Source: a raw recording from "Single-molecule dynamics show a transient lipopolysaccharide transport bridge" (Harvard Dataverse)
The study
The authors label one subunit at a time of the LPS transport machine (LptA, B, C, D or E) in bacteria, inferred to be live Escherichia coli, and film single molecules by TIRF microscopy, which lights only the cell side next to the coverslip. By general knowledge, these proteins carry LPS from the inner to the outer membrane.

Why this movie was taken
It is one of many recordings collected to measure spot lifetimes, with other subunits and treatments filmed for comparison. Cells here are untreated, with no stimulus recorded. Grey shows fluorescently labelled LptC, the inner-membrane-anchored subunit; tag, dye and exact strain are unknown. Cell outlines are not shown. There is one panel: 150 consecutive frames, 0.50 s apart, 0 to 74.8 s, the start of a 200 s recording. The field is a spot-rich 30.7 µm crop at 0.080 µm per pixel (enlarged 2x), lightly smoothed, background-subtracted, with fixed contrast; the brightest objects saturate. There is no bleach or drift correction. Spots are diffraction-limited and can vanish by bleaching, blinking or leaving the lit zone; some may be dye stuck to the glass.

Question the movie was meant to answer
How do individual LptC spots behave over time, and how long does each remain visible?

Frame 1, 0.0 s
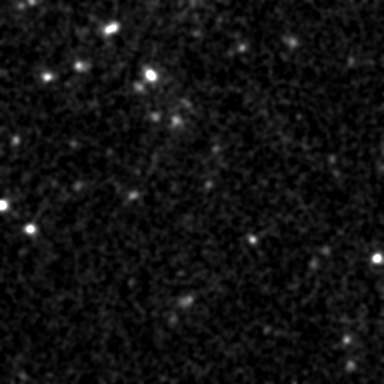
LptC sits in the inner membrane with the machine that lifts LPS, the lipid that armours the outer membrane. In other work, the ATP-driven LptB2FG transporter extracts LPS and passes it to LptC's periplasmic domain, then along a bridge of LptA to LptD and LptE, which insert it into the outer leaflet. An LptC in a complete bridge is tied to both membranes and should hardly move, whereas an unbridged one, alone or with LptB2FG, could diffuse in the inner membrane. Following each LptC therefore probes, indirectly, how long such connections last, although bleaching, blinking or leaving the lit zone can end a spot too.

At the start, labelled LptC is sparse: about two dozen discrete spots, some isolated and others loosely grouped, perhaps on the same cell, though no outlines confirm this. Brightness varies widely, but it does not simply count labels. A single LptC held still through the exposure piles its light into one bright spot, while the same LptC on the move is spread thin and looks faint. Two isolated saturated spots have almost the same brightness, as single held labels could, though small aggregates or dye stuck to the glass remain possible; two other bright ones are elongated, probably from overlapping labels. One frame cannot separate bridged from free LptC; persistence and movement must do that.

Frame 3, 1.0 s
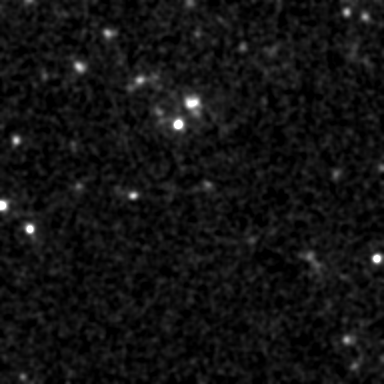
LptC already shows two behaviours: some molecules hold their place while others come, go or change within half a second. Several spots, bright and dim, stay essentially put, as expected for LptC locked into a bridge, though dye stuck to the glass would look the same.

Elsewhere, one isolated LptC spot fades by 0.5 s, and another is intact at 0.5 s but almost gone at 1.0 s; bleaching, blinking or resumed diffusion could each end them. Bleaching cannot explain the gains. In the crowded group, one spot brightens and sharpens while shifting slightly, another brightens beside it, and two new spots appear elsewhere. LptC probably entered the lit zone, recovered from blinking or slowed, perhaps because it was docked through LptA onto an outer-membrane partner. Joining LptB2FG alone, with which LptC forms a stable inner-membrane complex [PMC6744409], would not tie it to the outer membrane.

Both elongated bright objects lost most of their signal, one by 0.5 s and the other by 1.0 s, making stable, glass-bound aggregates less likely than a few labels briefly overlapping.

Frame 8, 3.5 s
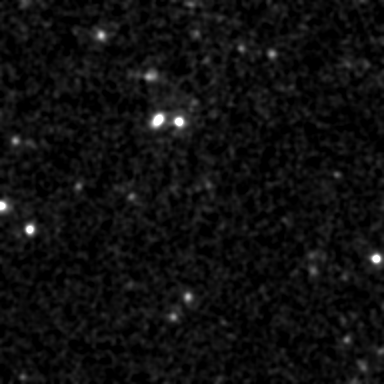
LptC seems to pass between held and mobile states within seconds, which an inner-membrane protein would do if it binds and leaves partners. In the crowded group, one LptC spot jumps about 1 µm and brightens by 1.5 s, keeps nearly the same place to 2.5 s, then smears and dims by 3.5 s: probably a hold followed by renewed diffusion, though blinking or overlapping labels could mimic it. A faint neighbour strengthens, shifting by up to about 0.8 µm, so brightness alone does not show immobility. The spot beside them draws out into a hook at 1.5 s, then fades away by 3.5 s.

Several saturated LptC spots, including two isolated ones, have hardly moved, consistent with bridges or with dye on glass. A fainter one dims in place, suggesting lost label rather than escape. Losses elsewhere, and a pair first seen at 3.5 s, remain ambiguous between photophysics and movement.

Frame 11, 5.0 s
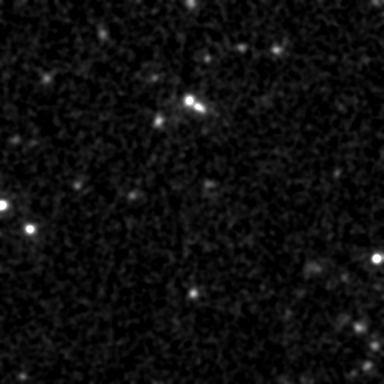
LptC's first clear hold in the crowded group ends here, while the molecules around it keep changing. One LptC had kept within about 0.4 µm since 0.5 s, as expected if it is tied to an outer-membrane partner. It dims at 4.5 s and is gone by 5.0 s, through release or bleaching. Its elongated neighbour resolves into two spots by 4.5 s, both dimmer, and one remains at 5.0 s, so overlapping labels probably supplied that brightness. On the other side, LptC that had faded brightens again and by 5.0 s has a second spot beside it, about 1 µm away. That partner is more likely another LptC than the lost one after a 1.5 µm move, because the LptC positions seen so far fall into separate patches there, probably different cells, and LptC cannot leave its own inner membrane.

The pair first seen at 3.5 s brightens, vanishes together at 4.5 s leaving a faint smear, then one spot returns about 0.5 µm from the old site. If it is the same molecule, it did not bleach; it blinked or roamed, so a short gap need not end a bound period.

Elsewhere one LptC probably shifts over 1 µm by 4.0 s, then holds to 5.0 s, as if captured. The isolated saturated spots remain fixed, still bridges or stuck dye.

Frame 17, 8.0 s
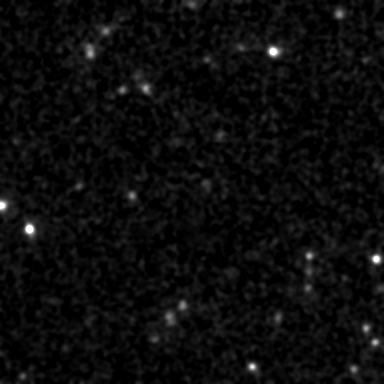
LptC now holds a site for a few seconds and then lets go or goes dark, so its contacts look temporary. In the crowded group, one LptC stays within about 0.4 µm from 5.0 s, dims at 7.5 s and is gone by 8.0 s. Its neighbour is diffuse at 6.0 s, compact and bright nearby by 6.5 s, missing at 7.5 s, and dimmer at the same site by 8.0 s. That suggests slowing by capture, then blinking or replacement at one docking site. Toward the top, another LptC smears, then sharpens and stays put from 7.0 s, though overlapping labels may add brightness.

The isolated LptC lower down holds until 6.5 s, stretches at 7.0 s, and by 8.0 s three spots lie along about 3.5 µm. They may be release plus arrivals along one rod-shaped cell, but identities are lost. The fixed saturated spots persist, still bridges or stuck dye.

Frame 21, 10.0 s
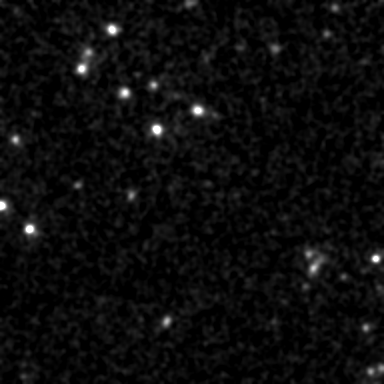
More LptC is now visible as compact, bright spots on the upper-left cells, probably because mobile molecules have slowed long enough for their light to gather in one place. Four spots there at 8.0 s become seven by 10.0 s. One strengthens from 9.0 s and stays within about 0.3 µm; its neighbour peaks at 9.5 s, then dims in place, suggesting overlap or lost label. Nearby, a site lit at 8.0 s is empty at 8.5 s, faint at 9.0 s and bright from 9.5 s, so LptC either blinked or was recaptured there. The left and right fixed spots barely change, arguing against a focus shift; with no stimulus recorded, the cluster is probably chance.

Of the lower three in a row, only the middle persists, held about 2 s and dimming from 9.5 s. The saturated spot toward the top dims in place at 8.5 s, is lost at 9.0 s and faintly returns, favouring photophysics over escape. In the lower-right trio, signal spreads into a branched smear, as expected for LptC diffusing in the inner membrane.

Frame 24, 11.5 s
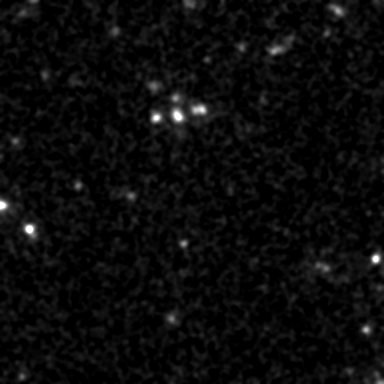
LptC's crowd on the upper-left cells is turning over within a second or two, so these holds look brief, as for weak or incomplete contacts. One LptC brightens in place at 10.5 s, dims by 11.0 s and is gone at 11.5 s. Another keeps its site to 11.0 s, then a spot appears about 0.9 µm away, probably release and re-capture, though replacement is possible. Between them, faint signal at 10.5 s sharpens into a bright spot by 11.0 s and stretches by 11.5 s: probably capture, then loosening or a second label. Its right-hand neighbour becomes two dimmer peaks about 0.5 µm apart, either two LptC or one that hopped during the exposure.

The topmost LptC alternates bright, dim, bright, dim at nearly one site, which suggests blinking or rebinding, so a gap need not mean release. Toward the upper right, a spot draws out about 2 µm, as diffusing LptC would. The fixed left and right spots persist, again arguing against focus drift.

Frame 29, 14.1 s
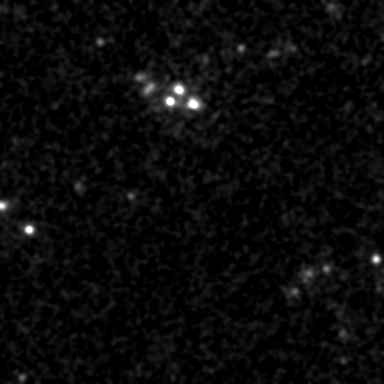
LptC shows both longer and shorter holds on the upper-left cells, and two new bright molecules settle in their middle. The left spot stays within about 0.5 µm for about 2 s before vanishing at 14.1 s. A central LptC stays within about 0.3 µm from 12.0 to 13.1 s; at 13.6 s two spots lie either side of its place, nearly 1 µm apart, and both are bright and compact at 14.1 s. One may be the same LptC joined by another, or both may be fresh arrivals. The brightest central spot of the previous view is gone by 12.0 s.

The right-hand LptC dims at 12.6 s and recovers in place, so that dip was not permanent bleaching. A second LptC appears about 0.9 µm away at 13.6 s, and by 14.1 s the newer site dominates: arrival, then release or darkening of the first.

Toward the lower right, scattered LptC signal gathers into one compact spot from 13.1 s, peaks at 13.6 s, then spreads again, probably a capture of about a second. Two faint spots, like the saturated ones, stay fixed, so a stable spot need not be bright.

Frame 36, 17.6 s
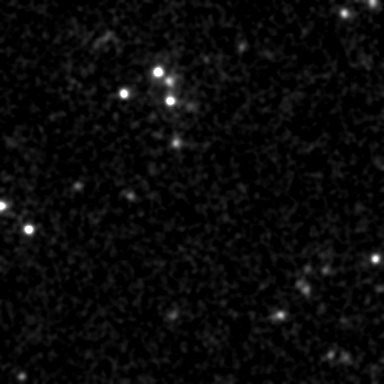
LptC beside a steadily held molecule appears to unbind and be caught again within half a second, while its neighbour stays put. In the upper-left group, the central LptC keeps one site for all 3.5 s at steady brightness, as expected if a full bridge anchors one label, though stuck dye remains possible. About 2 µm to its right, a bright LptC spot dims slightly, draws into a streak about 2 µm long at 15.1 s, is compact again by 15.6 s within about 0.5 µm, holds to 17.1 s and is gone at 17.6 s. The streak runs along most of the short patch where LptC has appeared there, as expected for a molecule diffusing along its cell within one exposure, so release followed by capture is plausible; a replacement would look similar. The third bright spot has vanished by 15.1 s.

Farther left, a faint LptC spot brightens in place between 17.1 and 17.6 s, and another bright one appears above the central molecule, probably through slowing or recovery from blinking. Near the upper-right edge, LptC sharpens and holds from 16.1 s. The steady left and right spots argue against focus loss.

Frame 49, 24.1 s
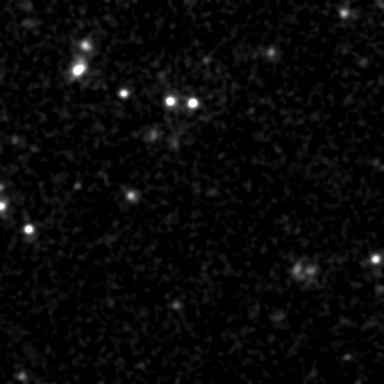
LptC on the upper-left cells now separates into anchored and roaming molecules side by side, which fits a mix of bridged and unbridged LptC. The left spot that brightened at 17.6 s and the central one both keep their sites for all 6.5 s. The left one is weaker at 24.1 s without moving, more like changing dye emission than release.

Around them LptC keeps exchanging. About 2 µm right of the central molecule, a patch empty at 17.6 s shows an elongated spot at 18.6 s, only faint signal at 19.6 s, a streak at 22.1 s and a compact bright spot by 24.1 s. This resembles diffusion ending in capture. The spots fall anywhere along more than 1 µm, so they show a short cell being explored rather than one proven docking point, and replacement is possible. Below, one LptC lingers within about 0.6 µm from 18.1 to 21.6 s. A spot that brightens about 1.8 µm away is a different LptC, because both are visible together at 21.1 and 21.6 s.

Farther left, spots change place between most views, as mobile LptC would. Toward the lower right, signal stays diffuse.

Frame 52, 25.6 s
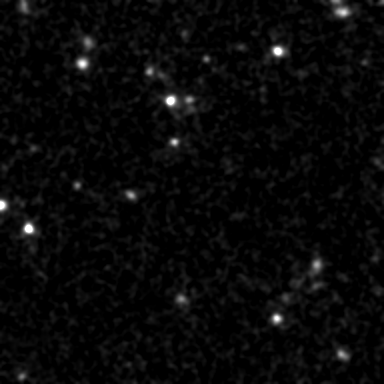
LptC's longest holds are now ending, apparently by loss of light rather than by drifting away. The left LptC on the upper-left cells, held in place for about 7 s and already weaker at 24.1 s, vanishes by 24.6 s with no streak or obvious neighbour to receive it. Bleaching would do that, so its visible time is only a lower limit on binding; fast release is not excluded. The right-edge spot, the one I called fixed, loses most of its light between 24.6 and 25.1 s but leaves about a sixth at the same place. It had already dimmed in place earlier, so it probably carries several labels losing their light in turn. No other LptC has appeared around it, which suggests dye stuck to the glass more than a bridge in a cell.

The central LptC stays bright and fixed. The site to its right holds until 24.6 s, then shows only haze, and a dim spot with a tail by 25.6 s: plausibly release, then weak recapture. Below them, a faint smear sharpens at 24.6 s and holds, as diffusing LptC would on capture. LptC also condenses similarly near the upper right and lower right, so these losses are not from defocus.

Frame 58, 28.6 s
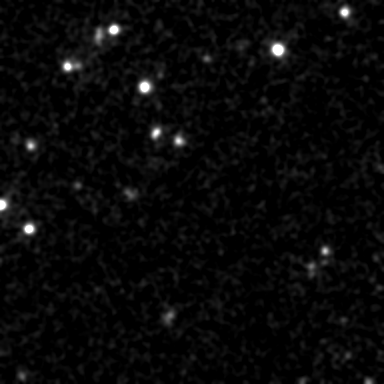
The longest-held LptC on the upper-left cells has ended its hold. This central LptC keeps its site and a steady brightness, apparently since about 14 s, until 27.1 s, dims in place at 27.6 s and is gone by 28.1 s, close to the single step expected of one label. Faint signal about 2.5 µm away at 27.6 s becomes a compact bright spot by 28.1 s. It is probably a different LptC: it lies in another patch of LptC positions, likely another cell, where a mobile molecule had just blurred out and could have been captured. The central loss is then best read as bleaching or release, undecided.

The right-hand site brightens slightly at 26.1 s, then disperses into haze, as release would. Below, two LptC spots about 1.9 µm apart are both nearly dark at 28.1 s and bright at almost the same sites by 28.6 s, so blinking or rapid rebinding can interrupt one apparent hold; they probably sit on separate cells, so the shared gap looks like coincidence. Other LptC stays sharp throughout, ruling out defocus. Farther left, a newly arrived LptC holds from 26.1 s while a neighbour disappears.

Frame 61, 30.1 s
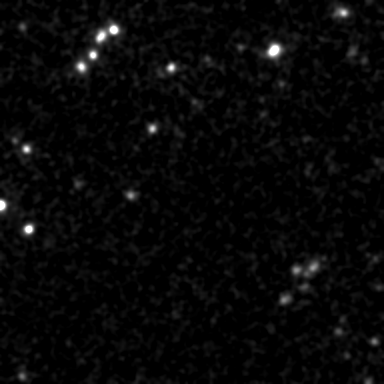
LptC on the upper-left cells is mostly between partners, letting go and being held again within a second or so. The molecule that became bright at 28.1 s is almost gone by 29.1 s, leaving faint patches on one side; in that direction, about 2.5 µm away, a compact spot appears at 29.6 s and holds. Release, diffusion and recapture fit that trail, though bleaching plus another arrival could mimic it.

The pair below goes dark together again at 29.6 s, and only its left member returns, within about 0.5 µm, after a faint smear. The smear tips the balance slightly from blinking toward brief unbinding.

Farther up, a held LptC dims beside a hooked streak, then four compact spots line up over about 4 µm by 30.1 s. They probably lie on two neighbouring cells, two on each, because the LptC positions seen so far trace two short rods there. The topmost stays fixed throughout, as do the left-edge spots, so focus is not the cause. Toward the lower right, LptC remains smeared and shifting, probably unbridged.

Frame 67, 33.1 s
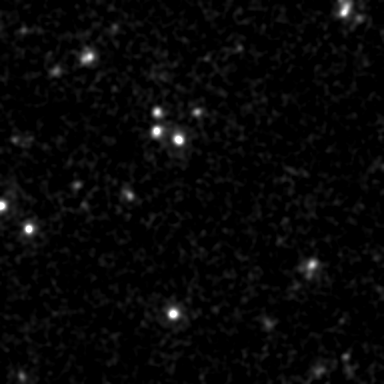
LptC is going through another round of letting go and being held, ending with several molecules held at once on the upper-left cells. Below the row of four, LptC brightens into a compact spot at 30.6 to 31.1 s, splits into two dimmer peaks at 31.6 s and fades to patches by 32.1 s, as expected for release. By 33.1 s four sharp spots lie within about 3.5 µm, probably on three neighbouring cells. One had slowed nearby at 32.6 s, another had been faintly at its site since 32.1 s, and one lies close to a place lit at 31.6 s, which could be a reused docking place, although chance returns are common on a cell this short. Capture is likely, though recovery from blinking would fit some.

In the row of four, the topmost LptC dims in place at 32.1 s and is lost by 32.6 s, more like lost emission than escape; one neighbour keeps its site to 32.6 s. The brightest upper-right spot vanishes within half a second, so its cause is undecided.

Lower down, smeared LptC sharpens and holds from 32.6 s, while the steady left-edge spots argue against a focus shift.

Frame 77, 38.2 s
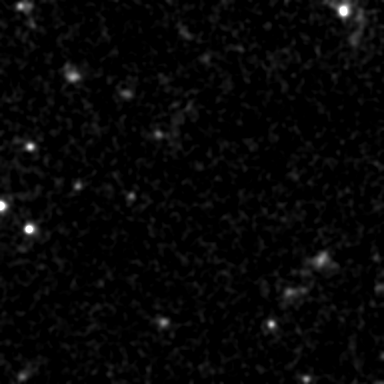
LptC on the upper-left cells empties and refills the same short stretch within seconds, though its returns spread along that stretch, so they need not mark fixed docking places. Of the four held there at 33.1 s, the brightest is gone by 34.1 s, and the left two run together into an elongated signal that is only faint at 34.6 s. Compact LptC is back by 35.1 s, two labels overlap, and one bright one is left at 37.1 s, all along about 2 µm that is probably one cell. The right-hand site also dims, brightens at 35.6 s and fades. Both bright spots of 37.1 s are lost by 38.2 s, through release or photophysics.

The bright LptC at lower centre spreads and dims by 34.1 s, disappears at 36.6 s, then comes and goes along about 2 µm, as if released and not firmly recaught. About 8 µm away, at the end of the lower-right group where LptC is usually smeared, one LptC sharpens at 35.1 s and stays put to 38.2 s, so those cells can hold LptC for seconds too. The upper-right LptC keeps its site through a dip at 35.6 s, and two dim spots at mid-left stay fixed, so focus is not the cause.

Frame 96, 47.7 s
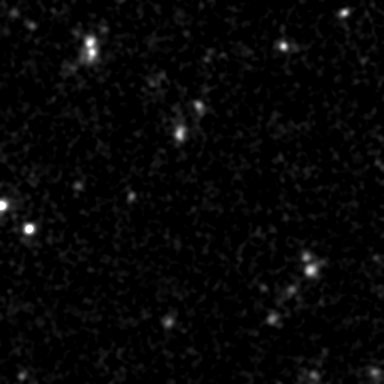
LptC on the upper-left cells goes through another wave of holding, with one site occupied far more exactly than the rest. This leftmost site keeps its spot within about 0.1 µm from 40.2 to 46.2 s, weakening at 43.2 s, nearly dark at 43.7 s and back in place by 44.2 s, then gone by 46.7 s. One anchored LptC that blinked fits best, though a successor at the same partner is possible. Beside it, LptC spreads into a broken ring at 43.2 s, condenses into four spots by 46.2 s, and leaves a close pair about 0.8 µm apart. To the right, LptC is bright at 39.7 s, absent at 40.2 and 40.7 s, bright again at 41.2 s, faint by 43.2 s and bright once more at 43.7 s, all within about 1 µm, so blinking and repeated recapture both fit.

Toward the lower right, LptC signal almost disappears at 41.2 s, then re-forms as spots in a row, as mobile molecules would when they slow.

The lower-central LptC stays within about 1 µm near one end of its cell throughout, perhaps loosely tethered. One upper-right LptC wanders almost as far, while the spot at the upper-right edge and the left-edge spots keep their sites, bridged or stuck dye, ruling out defocus.

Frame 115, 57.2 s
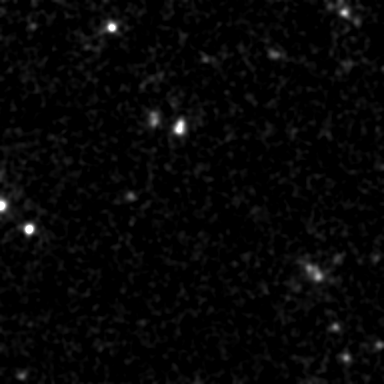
LptC in the upper-left area slows, gathers and then scatters again, probably through weak contacts made and broken within seconds, while one molecule settles near the top for longer. The close pair is gone by 49.2 s. About 5 µm from it, a zone holds LptC within about 0.9 µm from 49.2 to 52.2 s, is empty at 52.7 and 53.2 s, and is lit again from 53.7 s. At 55.2 to 55.7 s its spot is saturated and elongated, probably two overlapping labels. By 57.2 s it is empty, while two spots lie roughly 3 to 4 µm away, probably on other cells. The brighter was already visible at 56.2 and 56.7 s while the first zone still shone, so it is another LptC rather than the same one recaptured. The topmost LptC appears at 53.7 s and stays within about 0.5 µm to 57.2 s, briefly joined by a second label.

The lower-central LptC, which I called loosely tethered, is missing at 49.2 s, holds from 49.7 to 53.2 s, slides over 1 µm along its cell by 55.2 s, appears as two bright spots 2 µm apart at 55.7 s, then vanishes. Lasting tethering now looks unlikely.

The upper-right LptC creeps about 1 µm, while its neighbour at the edge and the left-edge spots stay put. If it is one molecule, it is neither stuck dye nor firmly bridged. A dim fixed spot at mid-left goes out in one step at 51.2 s, as one bleaching dye would.

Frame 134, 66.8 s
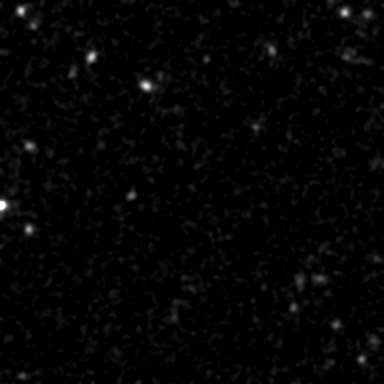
LptC on the upper-left cells keeps leaving and refilling a few zones, which fits repeated brief contacts better than one lasting bridge. One zone holds a spot within about 0.8 µm in every view from 58.7 s; it saturates as two merged labels at 60.2 s, nearly empties at 65.3 s, then brightens. A second zone, on a neighbouring cell, is lit until 61.7 s, dark at 62.2 s, and then flickers over about 1.6 µm to 65.3 s. Replacement or blinking would look similar, and such scatter does not point to one fixed docking site.

The topmost LptC stays at one site until 63.3 s, nearly 10 s after it appeared, one of the longest holds on these cells. A neighbour approaches to about 1 µm from 62.2 s; by 64.3 s the old site is almost dark, and weaker spots shift nearby until 65.8 s before all are gone. Loosening and release fit, but bleaching that left only the mobile neighbour would look much the same. By contrast, one left-side fixed spot drops to about a third of its light in place by 62.2 s and stays there, suggesting several labels of which some were lost. Its edge neighbour stays bright, arguing against defocus.

At lower centre, LptC repeatedly appears, vanishes and returns within about 2 µm, as unbridged molecules might.

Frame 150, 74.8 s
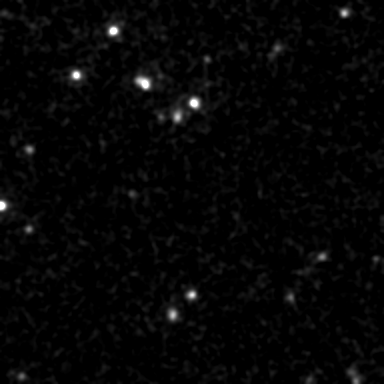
LptC on the upper-left cells is being held at several sites at once again, as mobile molecules are caught for seconds at a time. The central zone carries only faint, shifting signal from 68.3 to 70.3 s; a compact LptC forms there at 70.8 s and stays within about 0.8 µm to 74.8 s, when it looks like a merged pair. To its right, LptC holds from 68.3 to 70.3 s, stretches and moves about 0.6 µm by 71.3 s, holds the new site to 72.3 s, is absent at 73.3 s and is back nearby from 73.8 s. The move shows that a held LptC can shift its anchor, or that another replaced it; blinking explains the brief gap at least as well as recapture. Below, another holds from 69.3 to 70.8 s and is lost by 71.8 s. LptC returns about 0.6 µm away from 72.3 to 73.3 s, while a spot about 1.5 µm off at 74.8 s probably lies on another cell.

At lower centre, LptC occupies one site from 70.8 s, smearing at 72.3 s before sharpening, so it can be held there for seconds.

One mid-left LptC is missing from 69.3 to 74.3 s yet a spot lies near the same place at 74.8 s, either a long blink or a new LptC, so a dark gap alone does not tell bleaching from release. The edge spot stays bright, arguing against defocus. Spot lifetimes therefore mix binding with dye behaviour.

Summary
LptC is anchored in the inner membrane and, in other work, passes LPS from LptB2FG to an LptA bridge reaching LptD/E. A complete bridge should hold it still, while unbridged LptC should diffuse. Both behaviours appear here without any stimulus. Taken together, LptC positions over the movie fill short rods about 2 to 4 µm long, so the crowded upper-left group is several cells, and long jumps between its spots are mostly different molecules. Within these rods, compact LptC repeatedly blurred, vanished and re-formed within seconds. A streak at 15.1 s became a compact spot by 15.6 s, probably release and capture, and four spots sharpened by 33.1 s only to turn over by 38.2 s. Some sites held LptC longer: about 14 s ending at 27.6 s, 7 s ending at 24.1 s, and nearly 10 s ending at 63.3 s. Toward the lower right, LptC was more often dim and smeared, as if mobile. The left-edge, other left-side, right-edge and dim mid-left fixed spots sit outside every rod, with almost no other LptC ever seen around them, so they are probably dye or protein on the glass. The right-edge spot lost most of its light by 25.1 s but left a faint remainder. At 74.8 s several bright LptC spots were again held together.

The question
Partly answered. Most bright LptC spots last one exposure to about 2 s, some several seconds, and the longest clear hold in the upper-left rods is about 14 s. Nearly all spots lasting most of the movie lie off the cells and should be left out; one at the upper-right edge, beside other LptC, stays from about 16 s to the end. The smears at 15.1 and 22.1 s and the changes from 30.6 to 33.1 s best show mobile and held states alternating. Lifetimes cannot be read directly as bridge lifetimes: spots also dim in place (24.1, 27.6 s), return at the same place after a dark gap (43.7 s), and lose identity where they crowd. Spots present at the start or end have truncated durations. Without bleaching controls or comparison with the other subunits, no bridge lifetime follows.

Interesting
1. The upper-left site occupied from 40.2 to 46.2 s recovers within about 0.1 µm after going dark at 43.7 s, so one LptC or partner there is well anchored. By contrast, in most rods new holds recur at earlier sites no more often than random positions would, so fixed docking places are not established. LptD/E could still be the anchor; other outer-membrane proteins stay within about 0.2 µm [PMC5147803]. Moderately sure. Test with two-colour LptC and LptD, and a bridge-defective LptC.

2. LptC is bright and compact in the upper-left and lower-central rods but mostly dim and diffuse in the lower-right ones, where only about one spot in twenty is as bright as a third of those at upper left. The right-edge and left fixed spots start equally bright, so uneven lighting alone is unlikely. Cells may differ in their bridged fraction, perhaps with growth or LPS supply. Low confidence, since tilt or depth in the lit zone could differ. Test with cell outlines, faster tracking and a growth reporter.

3. Bright LptC spots in the rods fall only from about five to four per frame over 74.8 s despite continuous filming. Unlit LptC may diffuse in and replace bleached molecules. Moderate confidence; a slowly bleaching or recovering dye also fits. Test by varying laser dose, and compare with fixed cells.

